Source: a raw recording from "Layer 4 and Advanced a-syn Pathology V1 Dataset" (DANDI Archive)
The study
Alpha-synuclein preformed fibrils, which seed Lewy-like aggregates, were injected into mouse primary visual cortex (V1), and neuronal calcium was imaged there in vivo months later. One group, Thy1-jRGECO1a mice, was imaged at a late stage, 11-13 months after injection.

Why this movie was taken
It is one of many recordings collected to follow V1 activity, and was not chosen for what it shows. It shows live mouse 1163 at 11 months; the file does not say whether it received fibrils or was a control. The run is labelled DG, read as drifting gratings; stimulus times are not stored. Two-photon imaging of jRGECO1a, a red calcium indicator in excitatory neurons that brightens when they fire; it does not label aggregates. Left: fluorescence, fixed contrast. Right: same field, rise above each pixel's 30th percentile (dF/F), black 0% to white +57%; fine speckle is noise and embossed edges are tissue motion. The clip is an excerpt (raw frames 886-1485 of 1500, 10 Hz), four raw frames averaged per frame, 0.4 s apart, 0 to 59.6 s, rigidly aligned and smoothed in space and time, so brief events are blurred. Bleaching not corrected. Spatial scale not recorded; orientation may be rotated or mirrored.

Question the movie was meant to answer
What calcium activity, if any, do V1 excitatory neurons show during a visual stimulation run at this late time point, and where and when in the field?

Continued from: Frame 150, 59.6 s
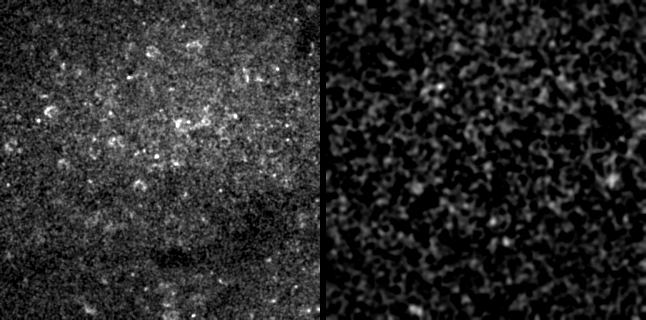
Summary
In V1, spiking opens voltage-gated calcium channels; jRGECO1a brightens as calcium enters, then dims within a few tenths of a second as pumps and buffers clear it, so second-long signals mean continued firing. Over this minute, excitatory neurons mostly fired a few at a time. Brief signals moved among the crescent-shaped edge neuron (about 2, 14, 18, 22.5, 26.5, 29, 42 and 58 s), its adjacent soma (0, 24, 32 and 44 s), the left ring (26.4 and 43.2 s), the upper ring (33.2, 37.2 and 58.4 s) and a soma above the vessel-like region (8.4, 24 and 36 s). The triangular, probably pyramidal, neuron was raised for about two thirds of the first 25 s, saturating dF/F near 7.6, 13.6 and 21.6 s, then stayed mostly silent until another strong burst at 46.4-47.2 s. Around single-cell events the neuropil rose and fell together, by up to 9%, about every 4 s. The largest rise, at 19.2-19.6 s, brought the most cells with it; smaller groups joined at 43 and 46 s. Between events the somata were almost silent, as at 16.4 s. Bright puncta kept their pattern through nearly all of this, so depth shifts explain little, except around 43-44 s.

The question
The movie answers this in good part. Excitatory neurons in this animal still show sparse, brief calcium transients at 11 months, scattered through the field, with repeats in a few cells. The neuropil also shows a field-wide rhythm of about 4 s. The same rhythm is present in the four other grating runs examined, one from this mouse and three from others, but is not detectable in this mouse's spontaneous run. It is therefore probably locked to the gratings, in line with the reliable neuropil responses to moving gratings in V1 [PMC5519560]. It is weaker over the dark vessel-like region and leaves the puncta unchanged, which argues against stray light, laser drift or motion. The edge neuron's bursts also keep to a 4 s spacing, though with missed cycles, so it is the best candidate for a visually driven cell; the triangular neuron does not. Stimulus times and treatment status are not stored, so no event can be matched to a given grating, and the activity cannot be called normal, reduced or heightened.

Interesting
1. The triangular neuron combines bright baseline fluorescence with long, strong bursts that ignore the 4 s rhythm and cluster early in the clip. It could be unusually active or calcium-loaded, or simply express more indicator. Confidence in repeated firing is fairly high, in abnormality low. A calcium-insensitive structural label would separate expression from calcium; comparing control animals would test abnormality.

2. The crescent-shaped edge neuron and its adjacent soma are active at different moments, one falling silent as the other rises near 24 and 44 s. They might share local input but prefer different gratings, or different parts of the stimulus cycle. Confidence that they alternate is moderate, in the cause low. Aligning the full recording to stimulus times, against time-shuffled data, would test this.

3. Many small, bright puncta persist from 0.0 to 59.6 s without clear transients of their own. jRGECO1a is known to accumulate in lysosomes marked by LAMP-1, where it barely responds [PMC4846379]; age-related lipofuscin is the alternative. Persistence is fairly certain, identity is not. Spectral imaging, unlabelled age-matched tissue and LAMP1 staining could identify them; phospho-synuclein staining would test any link to pathology.

